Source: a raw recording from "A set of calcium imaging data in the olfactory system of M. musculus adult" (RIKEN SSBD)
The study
The authors use in vivo two-photon GCaMP imaging at several levels of the adult mouse olfactory system and compare activity during nasal airflow and during odors. This is one recording of many; it was not chosen for what it shows and may be uneventful.

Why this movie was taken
It is trial 3 of field "posterior1" at airflow rate 100 (probably mL/min), in a series that repeats this field at rates including 50, 100, 200 and 300. It films olfactory sensory neuron axon terminals in olfactory bulb glomeruli. GCaMP variant and mouse line are not given. Both panels show the same 509 x 509 µm field (1.99 µm per pixel). Left: GCaMP fluorescence in gray, lightly smoothed. Right: dF/F against the mean of 0-9 s, blurred; black is no change, red +12%, yellow +32%, white +60% or more, blue -10%, cyan -20%. There are 104 frames, 0.429 s apart, from 0.0 to 44.2 s, with a 3-frame running mean. Airflow times are not recorded; onset near 13 s is only inferred from sampled trials of the series, and the end is unknown. Motion and bleaching are not corrected. Single sniffs cannot be resolved, and fast flicker or banding may be aliasing.

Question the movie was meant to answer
Does the calcium signal in these axon terminals change during nasal airflow at this rate, and if so where and when?

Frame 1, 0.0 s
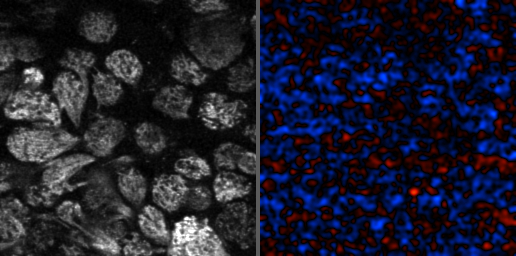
Olfactory sensory neurons in the nose send their axons to the olfactory bulb, where they end in glomeruli, and GCaMP in those terminals fills about thirty of them here, most roughly 60-100 µm across. From other work, each glomerulus collects axons from neurons expressing one odorant receptor, and calcium entering the terminals drives glutamate release onto mitral, tufted and periglomerular cells. The mottled texture inside each glomerulus fits labelled terminals interwoven with unlabelled dendrites, while the dark surrounds probably hold juxtaglomerular cell bodies and other unlabelled tissue. Several glomeruli taper to a point and fibrous strands run between others, probably axon bundles entering from the nerve layer.

Many sensory neurons are known to respond to mechanical stimulation as well as odor, through signalling that involves cAMP, so airflow alone may raise terminal calcium. This trial tests which glomeruli do so at rate 100.

For now the terminals appear to be at baseline. Deviations from the 0-9 s mean are small, of both signs, and ignore glomerular borders; their horizontal banding suggests aliasing or slight motion. Bright glomeruli, such as the large one at the field's edge, need not be more active, since resting brightness also depends on GCaMP level, axon density and depth.

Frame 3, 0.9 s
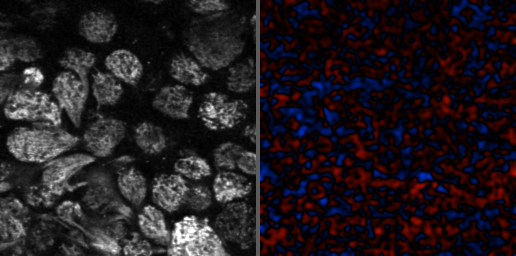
The axon terminals stay at rest, with no glomerulus switching on or off. Deviations that leaned slightly below the 0-9 s mean now lean slightly above it, but by only a few percent, and they cross both glomeruli and the dark tissue between them. A true terminal response should instead fill individual glomeruli, because calcium would rise together in axons sharing a receptor. The drift is therefore more likely a small change in focus, brain position or detection than sensory input. A weak breathing-linked rhythm in the terminals could still be hidden, since sampling is too slow to follow each breath.

The one hot spot at the start lay at the margin of a single glomerulus and was gone by 0.9 s. A slight shift of that edge, or noise, explains it better than calcium entry, though activity in a few axons cannot be excluded.

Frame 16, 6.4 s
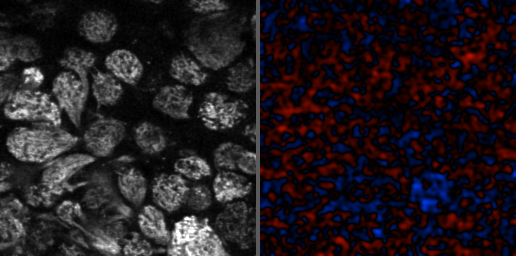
Most axon terminals remain at baseline, but one glomerulus now departs slightly from its neighbours. By 6.4 s its fluorescence is about 3% below its own 0-9 s mean, with patches 6-8% below, and the dip fills much of its outline while adjacent glomeruli stay at their means. This is the first deviation to follow a glomerular border, as expected if axons sharing a receptor change calcium together. A focus shift should have affected its neighbours too, so it explains this less well, but a change this small is barely larger than the ordinary baseline swings.

The same glomerulus was about 3% above its mean at 4.7 s, although within a wider band of raised signal, and showed no clear change at 5.6 s. Its terminals may have fluctuating resting input, perhaps breathing-linked firing that slow sampling turns into slower swings, with the dip marking a lull rather than active inhibition. One brief dip cannot settle this, and it precedes the inferred airflow onset. Elsewhere, the small field-wide drifts still cross glomeruli and the dark tissue alike, so they give no evidence of sensory input.

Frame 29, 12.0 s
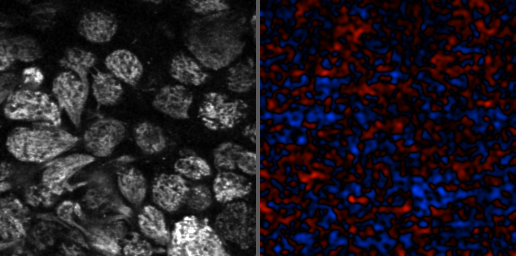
The axon terminals show no glomerulus-wide calcium rise through 12.0 s, so the field is still close to rest shortly before the inferred airflow onset. Most glomeruli only flicker a few percent either side of their mean, in patches and bands that also cross the dark tissue between them.

The glomerulus that dipped at 6.4 s loses its clear outline by 7.3-8.2 s, then shows patchy low signal again from 9.4 s. By 11.2 s and 12.0 s the low area spills into the edge of the dimmer glomerulus beside it and, at 11.2 s, into a wider band. Terminals there may have slightly less resting input than in the baseline average, for example if breathing-linked firing has slackened. But the spread beyond one border weakens the earlier argument against focus or position drift. Bleaching is unlikely, because the field as a whole has not dimmed. Nothing here requires active suppression, and this unstable baseline means that only a rise clearly exceeding about 10% and filling a glomerulus would be convincing as an airflow response.

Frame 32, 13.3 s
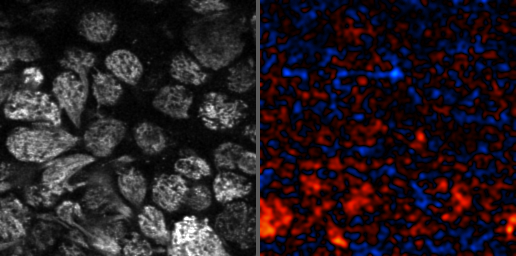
Terminals in a few glomeruli are now taking up calcium, the first change to reach the roughly 10% bar set earlier. Between 12.9 and 13.3 s, the glomerulus at the lower left edge rises by about 10% on average and by more than 15% in places. Rises of similar or slightly smaller size appear in the dim glomerulus amid the fibre strands, in another at the opposite edge, and in a small spot along the strands. The timing fits the inferred airflow onset, so stronger flow has probably increased firing in some sensory neurons, by mechanical stimulation or by trace odor in the air. The running mean blurs the exact start.

The dim neighbour of the earlier dipping glomerulus also rises by nearly 10%, while the dipping one stays near its mean. Such divergence between adjacent glomeruli favors receptor-specific input over focus drift. Glomeruli in the upper half and the brightest one show no clear response. The patch near the curved glomerulus was already raised at 12.0 s, so it may be unrelated.

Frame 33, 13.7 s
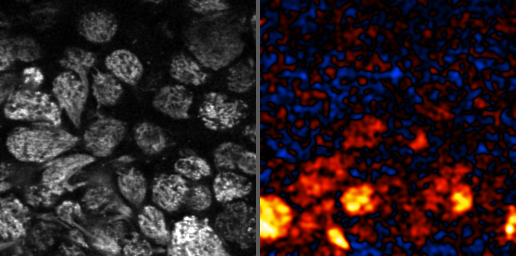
Calcium entry into the axon terminals is now strong and clearly sorted by glomerulus. In one frame interval, five places climb together to an average of roughly 25-35% above rest: the glomerulus at the lower left edge, the dim one amid the fibre strands, the dim neighbour of the earlier dipping glomerulus, the one at the opposite edge and the small spot along the strands. Dark tissue beside them stays near baseline, so drift cannot explain this. Many axons sharing a receptor have probably begun firing together; the running mean could make an abrupt start look gradual.

A second, weaker group reaches only about 5-10%, including the curved glomerulus, a rounded one farther from the strands and the glomerulus that dipped early. The curved one's signal now spreads along its outline, so the patch I called possibly unrelated is probably part of the response. The brightest glomerulus and most in the upper half remain quiet, suggesting receptor-specific sensitivity to airflow or a trace odor; in other rodent recordings about half of glomeruli respond to airflow, with strengths that differ between glomeruli (PMC13116878). Dim glomeruli may look stronger partly because their resting fluorescence is low.

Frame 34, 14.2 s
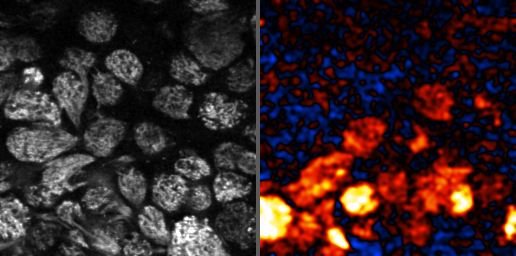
The axon terminals keep gaining calcium, and more glomeruli join in. The five early responders now average roughly 45-50% above rest, and the lower left edge glomerulus and the dim one amid the strands pass 60% in places. The curved and rounded glomeruli, weaker before, fill out to their borders at roughly 10-15% on average, as does the glomerulus that dipped early, beside its stronger dim neighbour.

A tapered glomerulus beside the strands and a rounded one in the upper half now average about 7-8%, so the upper half is no longer wholly quiet. These late joiners may have less sensitive receptors or later firing. Equally, they may be slow small rises that only now clear the noise, since GCaMP accumulates signal over successive sniffs.

One small glomerulus responds on only one side, perhaps because two axon populations overlap there. The brightest glomerulus still shows no rise, and gaps between active glomeruli stay near baseline, so the response remains selective.

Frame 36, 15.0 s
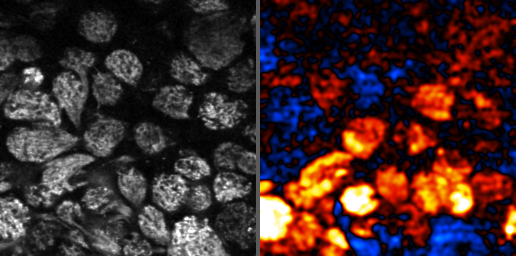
The sensory axon terminals now split into different time courses. Weaker glomeruli are still gaining calcium: the curved one, the rounded one and the one that dipped early average about 20-25% above rest, while the tapered one and the rounded one in the upper half approach 15%. This continued climb suggests ongoing input accumulating over successive sniffs. The dim neighbour, an early strong responder, has stopped rising, and the small spot along the strands and the opposite-edge glomerulus already decline. Their neurons may be adapting, or their terminals may be under presynaptic inhibition; a shift of one thin structure would not explain a fall in both places. Near the display maximum, further rises in the lower left edge glomerulus are hard to see.

The brightest glomerulus falls by about 6% on average, and up to 10% in places, as its neighbours rise. A small upper-half glomerulus and a broad one at the left edge dip by about 4-5%. These falls exceed the 1-3% swings these glomeruli showed at rest, and they begin within two seconds of the first rises. Their terminals may be losing resting input or being suppressed by the same stimulus, although a small tissue movement caused by the flow remains possible.

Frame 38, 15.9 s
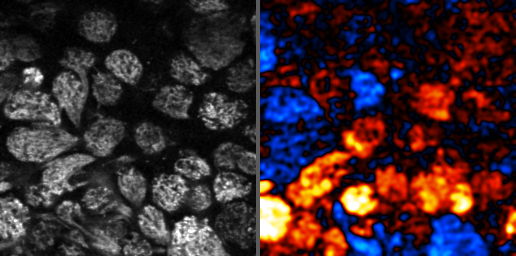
Calcium has passed its peak in almost every responding terminal field, strong and weak alike. Between 15.0 and 15.9 s the lower left edge glomerulus eases only from about 56% to 50% above rest, but the dim one amid the strands falls from 52% to 44%, the dim neighbour of the earlier dipping glomerulus from 53% to 42%, and the opposite-edge glomerulus and the strand spot lose a third to a half of their signal. The curved, rounded, upper-half and small responders weaken too, the rounded one keeping a stronger side. A fall shared by so many receptor populations so soon after onset suggests that input is adapting or being inhibited, while the high remaining signal leaves room for continued firing.

Other terminals sink further below rest. The small upper-half glomerulus and the brightest average about 9% below their means, and the broad left-edge one about 7%, across most of their outlines. Their neurons may have lost tonic, breathing-linked firing. Inhibition from active neighbours is less likely, because GABA-B control of sensory terminals is reported to act largely within a glomerulus (PMC7335155); dopaminergic short axon cells do extend to many glomeruli, and D2 receptors can inhibit the terminals (PMC7304284). A uniform loss of light is unlikely, since other quiet glomeruli stay near baseline, but uneven focus drift remains possible.

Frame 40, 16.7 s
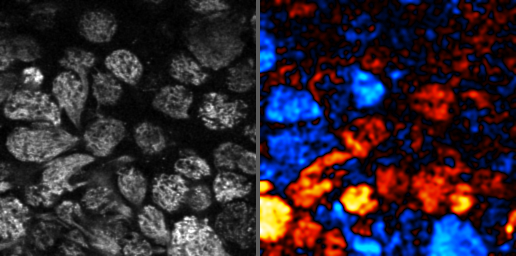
Calcium keeps falling in nearly all the responding terminals, including the strongest. Between 15.9 and 16.7 s the lower left edge glomerulus drops from about 50% to 39% above rest, the dim one amid the strands from 44% to 29%, and the dim neighbour of the earlier dipping glomerulus from 42% to 26%. The curved and rounded glomeruli fade too, and the small responder below the upper-half one is nearly back at baseline. Calcium clearance probably now outpaces entry, because of adaptation, presynaptic inhibition or weaker flow. The decline is gradual and much signal remains, but slow GCaMP decay means this does not prove continuing input.

The small upper-half glomerulus, the broad left-edge one and the brightest one meanwhile deepen to an average of about 11-13% below rest. If flow had simply stopped, their terminals might be expected to start recovering, so continuing suppression or lost tonic firing fits slightly better. A shared dimming could add to both trends, although several quiet glomeruli remain near baseline.

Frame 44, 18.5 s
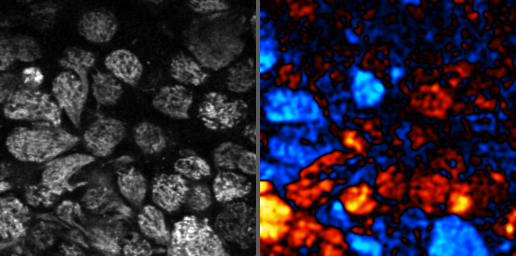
The rapid loss of calcium ends, and several responding terminals settle at a lower, sustained level. After falling from 39% at 16.7 s, the lower left edge glomerulus holds near 31% above rest from about 17.6 to 18.5 s. The dim neighbour of the earlier dipping glomerulus steadies at 22-24%, and the opposite-edge glomerulus, the strand spot and the upper-half responder also level off. A strong start followed by a weaker plateau suggests that input continues after partial adaptation or presynaptic inhibition, since GCaMP decay alone should keep falling. The dim glomerulus amid the strands is slower to settle, slipping from about 29% to 18%, and the curved one fades to about 6%, so the extent of adaptation probably differs between receptor populations.

The rounded glomerulus loses most of its response, leaving a small elongated patch near the curved one. That patch may be a separate axon bundle or a subset of terminals with longer-lasting input, though an edge shift is possible.

The brightest, small upper-half and broad left-edge glomeruli stay about 12-14% below rest on average, with little further deepening. Their level thus steadies at about the same time as the responders, as expected if one lasting stimulus holds both.

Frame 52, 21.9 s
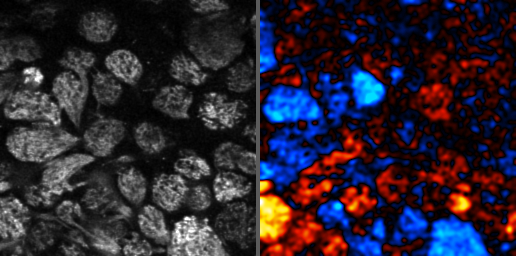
Sensory input probably continues, because several terminal fields hold steady levels. Over these 3.4 s the lower left edge glomerulus stays near 30% above rest, the dim neighbour of the earlier dipping glomerulus near 23%, the opposite-edge glomerulus near 14%, the strand spot near 10% and the upper-half responder near 6%. A plateau this long, shared by fields of very different strength, is hard to explain by GCaMP decay, so these axons are probably still firing. Others keep fading: the dim glomerulus amid the strands slips from about 18% to 11%, and the glomerulus that dipped early from about 7% to 2%. Adaptation or presynaptic inhibition may therefore be stronger or slower in those receptor populations.

The curved glomerulus holds its signal mainly along its upper margin, which joins the fading elongated patch. That could be a longer-active axon subset, but low signal beside this strip makes a slight edge shift equally plausible.

The small upper-half, broad left-edge and brightest glomeruli remain about 12-15% below rest. An oval glomerulus next to the brightest joins them, at about -8%. Steady plateaus above and below rest fit a lasting stimulus, through lost tonic firing or suppression, though drift could contribute.

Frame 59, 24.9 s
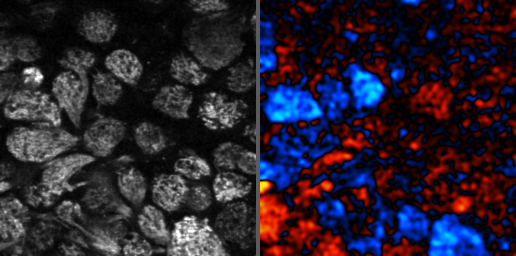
Calcium is now falling together in terminals that had followed different time courses, so sensory drive has probably dropped. The lower left edge glomerulus holds its plateau near 31% until about 23.2 s, then falls to about 12% above rest by 24.9 s. Over the same steps, the dim glomerulus amid the strands drops from about 12% to 3%, the dim neighbour's core from about 20% to 11%, and the opposite-edge glomerulus from 15% to about 1%. The tapered glomerulus and the one that dipped early also approach baseline. Such a shared decline suggests flow ended near 23.5-24 s, with GCaMP decay setting the tail; continued adaptation remains possible because the offset was not recorded. Just before it, near 23 s, several weaker responders rose by a few percent together, but horizontal banding came with this rise, so it is weak evidence of new input.

The upper-half responder fades little, and the curved glomerulus keeps a narrow upper strip, perhaps an edge shift.

The small upper-half and brightest glomeruli have eased by only about 2%, and the broad left-edge and oval ones have not recovered. If the stimulus was holding them down, recovery should follow.

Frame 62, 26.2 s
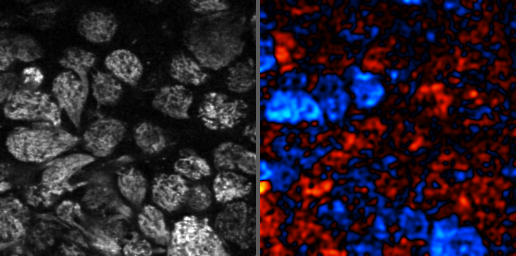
The terminals keep clearing calcium, and no new input is evident in the main responders. By 26.2 s the lower left edge glomerulus has fallen from about 12% to 5% above rest. The dim one amid the strands has no coherent signal left, and the dim neighbour's core has almost merged into the background. A smooth fall over about a second suits GCaMP decay after input has dropped, although lingering weak firing cannot be excluded. The upper-half responder is an exception, steady at about 6%.

Some below-rest glomeruli begin to return as the responders fade: the small upper-half one rises from about -13% to -9%, and the oval one and the brightest ease by about 2%. That fits relief from suppression or resumption of breathing-linked firing, and bleaching alone would not reverse. The broad left-edge glomerulus, however, has not begun to recover, so drift may contribute there.

A dim glomerulus near the upper left edge, silent during the main response, climbs from about 3% to 8%. Its axons may fire more once flow has dropped, but the glomerulus touching it stays below rest, so a small change in imaging depth could also produce this. A small persistent spot at the left edge, bordered by low signal, is equally ambiguous.

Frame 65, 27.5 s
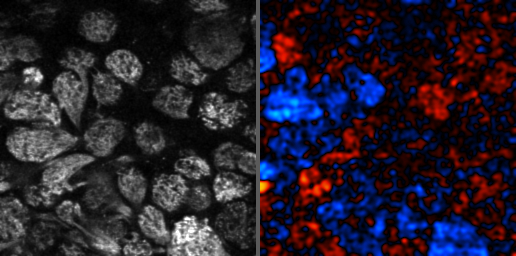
Calcium in the strongest airflow responder is now back to rest, so little sustained drive remains there. Between 26.2 and 27.5 s, the lower left edge glomerulus goes from about 5% above rest to baseline, finishing the smooth fall expected from calcium clearance and GCaMP decay.

The upper-half responder stays at about 6%. Its axons may still be firing weakly, or this small rise could be slow baseline variation. The dim glomerulus near the upper left edge holds its new rise at about 9%.

The lower end of the curved glomerulus stays about 13% above rest, while the strip along the upper margin persists. With low signal beside them, these and the left-edge spot fit a small tissue shift at least as well as renewed axon input.

The glomeruli that were held below rest continue to recover unevenly. The small upper-half one has regained half of its loss since flow probably ended, reaching about -7%, and the brightest eases to about -7%, while the broad left-edge one only begins to lift, to about -10%. A recovery that starts as the responders fade fits removal of suppression or resumed resting firing, and it argues against bleaching. Slow return of the tissue after the flow would look similar.

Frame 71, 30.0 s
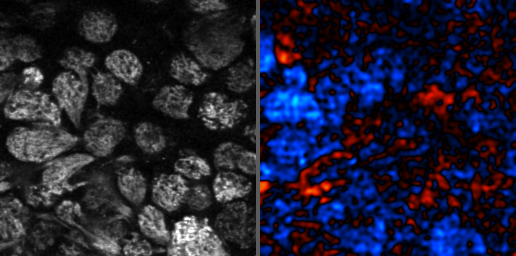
The sensory terminals stay near rest or below it, with no new airflow response. The lower left edge glomerulus and the dim one amid the strands, the strongest responders, dip about 3-4% below rest through 30.0 s, so their input has not resumed. The upper-half responder holds at about 6-7% until 29.2 s, then dips briefly to about 4%, no larger than ordinary flicker.

In the curved glomerulus, the remaining signal thins into a rim along its upper margin and a few spots at its lower end, while much of its interior returns toward baseline. Narrow low-signal strips run beside this rim. Calcium in axons sharing a receptor should fill more of the glomerulus, so a small tissue shift explains the residue better than lasting input. The tissue has moved sideways by only about half a micrometre or less, enough to mark sharp borders but not to change a whole glomerulus; a small change in depth cannot be judged. The left-edge spot also weakens.

Recovery from the dips pauses. The broad left-edge glomerulus stays about 10-11% below rest, and the small upper-half one and the brightest about 6-7%. The dim glomerulus near the upper left edge keeps most of its rise, at about 7%.

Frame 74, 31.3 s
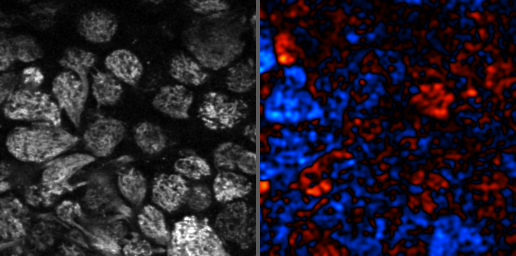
The airflow response has not returned: the lower left edge glomerulus and the dim one amid the strands show no coherent rise. The clearest change is recovery in the small upper-half glomerulus, whose terminals climb from about -7% at 30.0 s to -2% by 31.3 s, nearly back to rest. The broad left-edge one eases from about -11% to -8%, while the brightest stays near -6%. Such a reversal argues against bleaching, and its different speeds argue against one uniform change in light; resumed resting firing or slow, uneven tissue movement could produce it.

The upper-half responder stays at about 6%, and the dim glomerulus near the upper left edge at about 9%. Because both signals outlast the main responses by several seconds, GCaMP decay alone is unlikely to explain them. Their axons may fire weakly, perhaps with breathing, though a slow baseline drift of this size remains possible. The curved glomerulus keeps its rim and lower spots, with a little more signal just inside the rim, still too uneven to show renewed input.

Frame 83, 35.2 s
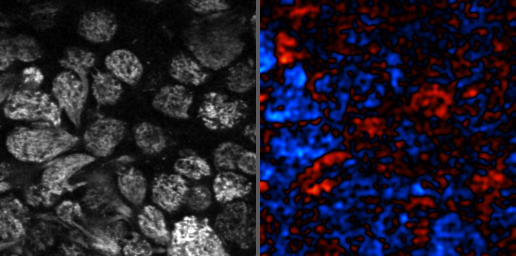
Airflow-evoked input has not returned: the lower left edge glomerulus and the dim one amid the strands stay at or slightly below rest through 35.2 s. The terminals instead show slow, weak drifts.

The dim glomerulus near the upper left edge reaches its highest level, about 11% above rest around 32-34 s, then eases to about 8%. It was silent during the main response, so its axons may respond to the end of flow rather than to flow, unless a change in imaging depth has brought more of its terminals into view.

In the curved glomerulus, the upper rim broadens into a band by 33.5-34.3 s, then narrows a little. This wider filling makes a pure edge shift less convincing, and a subset of its axons may have weak ongoing firing. However, the large tapered glomerulus across its upper border stays low, and opposite changes in touching glomeruli fit a slow change in imaging depth at least as well.

The upper-half responder changes little, at about 4-5%. The small upper-half glomerulus stays within about 3% of rest, the brightest has recovered to about -4%, and the broad left-edge one remains near -7%. Recovery is therefore advanced but uneven long after the main responses.

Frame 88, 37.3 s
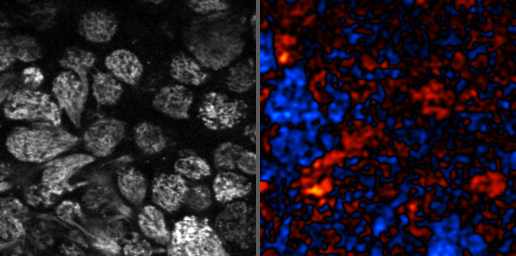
Calcium creeps up in a few terminal fields, but the main airflow response does not return: the lower left edge glomerulus and the dim one amid the strands stay near baseline. The lower end of the curved glomerulus climbs from about 11% to 17% above rest by 37.3 s, with spots above 25%. A glomerulus near the opposite edge, separate from the strong early responder there, rises from about 4% to 7%, and the upper-half responder stays at about 5%.

The filling of separate glomeruli could reflect weak, breathing-linked firing in particular receptor populations. However, a rise of about 5% also spreads through much of the round glomerulus beyond the curved one's tip, joining its upper band across their border. Meanwhile, the tapered glomerulus becomes slightly less low, and weak low signal around the strands breaks up. Such gradual, partly shared changes fit slow tissue drift at least as well as renewed input.

The small upper-half glomerulus is now back at rest, while the broad left-edge and brightest ones remain about 5-6% below it. The terminals that lost signal during the flow therefore return to rest at different rates.

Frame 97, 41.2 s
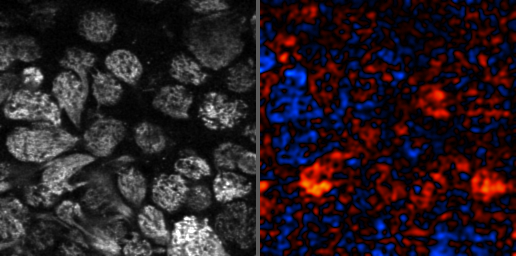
Calcium rises slowly in a few terminal fields, and the signal follows glomerular borders better than before. In the curved glomerulus, the lower end and upper band increasingly join by 40.3-41.2 s, with the lower end near 20% above rest. The late riser near the opposite edge climbs from about 7% to 12%, while the upper-half responder stays at about 6%. The rise in the round glomerulus beyond the curved one's tip partly fades, which weakens the shared-drift argument I made at 37.3 s and makes weak ongoing firing in separate receptor populations more plausible.

This is not a repeat of the airflow response, because the lower left edge glomerulus, the dim one amid the strands and the early responder at the opposite edge stay near baseline. Drift also remains possible: late in the interval, neighbours of the late riser gain a few patchy percent. The dips have almost ended, with the small upper-half glomerulus at or just above rest and the brightest and broad left-edge ones only about 3-4% below it. Their terminals thus regain resting signal some 17 s after the flow probably stopped.

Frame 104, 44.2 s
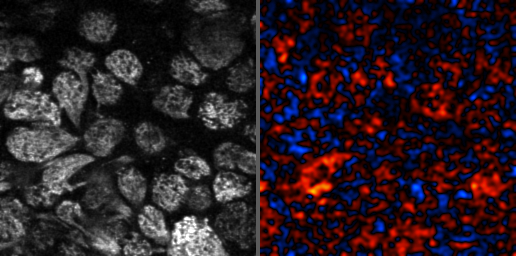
The slow terminal signals seen late in the trial stop building, and the recording ends without a second airflow response: the lower left edge glomerulus and the dim one amid the strands stay near baseline. The late riser near the opposite edge slips from about 12% to 9% above rest. The upper-half responder holds until about 42.1 s, breaks up by 42.9 s, then partly refills. These separate time courses could reflect weak, fluctuating firing in different receptor populations, but they are close to the size of the baseline swings.

The curved glomerulus keeps its bright lower end and upper band, while its middle thins by 44.2 s. That uneven pattern makes the case I made at 41.2 s for ongoing firing less secure, and tissue shift remains a good alternative. The brightest and broad left-edge glomeruli return to within about 1% of rest, and the small upper-half one is already about 2% above it. The dips have therefore reversed fully, which bleaching alone would not do; recovering resting input or slow tissue return is more likely.

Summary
Olfactory sensory neurons send axons into bulb glomeruli, where, from other work, axons sharing an odorant receptor converge and terminal calcium drives glutamate release. Until about 12.5 s the terminals showed only small, patchy swings of a few percent. At 12.9-13.3 s calcium began rising in a few glomeruli. It peaked at 14.6-15.0 s, when the lower left edge glomerulus, the dim one amid the fibre strands, the dim neighbour of the glomerulus that dipped early, one at the opposite edge and a strand spot averaged about 45-55% above rest, and others 15-25%.

Almost all responders then fell within 2-3 s, probably through adaptation or presynaptic inhibition. Several settled on a plateau, near 30% in the lower left edge glomerulus, that lasted until about 23.2 s; they then fell together and neared baseline by 27.5 s. From 15 s several other glomeruli, including the brightest, sank 12-15% below rest, and after about 24 s they recovered at different rates, the small upper-half one by 37 s and the rest by 44 s. A dim glomerulus near the upper left edge rose by about 10% only after the main response. Later signals in the curved glomerulus and a separate one near the opposite edge were weak and uneven.

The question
Yes: terminal calcium changes, and the change is selective. Responders fill individual glomeruli, mostly in the half of the field containing the strands, while many others stay near rest (13.7 s against 0.0 s). It starts at 12.9-13.3 s, peaks around 15 s, continues as a plateau (18.5 s, 21.9 s) and is largely gone by 27.5 s. Drift cannot easily produce this, since the tissue moved sideways by about half a micrometre or less.

The link to airflow is inferential, because flow times were not recorded. It is strengthened by other trials of this field: three at rate 100 and one each at 50 and 200 start at the same time. Plateaus at 100 and 200 end together near 24 s; at 50 the strong responders show only the early peak, and at 200 they stay much higher. This suggests rate dependence, with one trial compared at each other rate. None of it separates mechanical stimulation from trace odor or altered breathing.

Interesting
1. Responders adapt to different extents: by 21.9 s the lower left edge glomerulus keeps about half its peak, while the dim one amid the strands keeps about a fifth. Receptor populations may differ in adaptation or presynaptic inhibition. I am fairly sure of the difference, unsure of its cause. Recorded flow and GABA-B and D2 receptor blockers would test it.

2. Some glomeruli fall below rest during the response and recover afterwards. The small upper-half one does so in every trial examined, so bleaching or chance drift is unlikely. At rate 50 it stays low after the strong responders have returned to rest, which makes lateral inhibition from them less likely, as does evidence that GABA-B control of these terminals is largely intraglomerular (PMC7335155). Loss of tonic or breathing-linked firing fits better, but fine texture also shifts slightly in a glomerulus that does not dim, so tissue movement caused by the flow remains possible. Confidence is moderate that the dip is stimulus-linked, low on cause. A calcium-insensitive reference label would separate these.

3. Strong responders cluster on one side of the field and are often dim at rest. Low resting fluorescence inflates their dF/F, but the same glomeruli also show the largest absolute rises, so it is not the whole explanation. Flow-sensitive receptors might map together. I am moderately sure of the clustering, unsure of its meaning. Wider fields, filtered air and receptor-tagged lines would help.

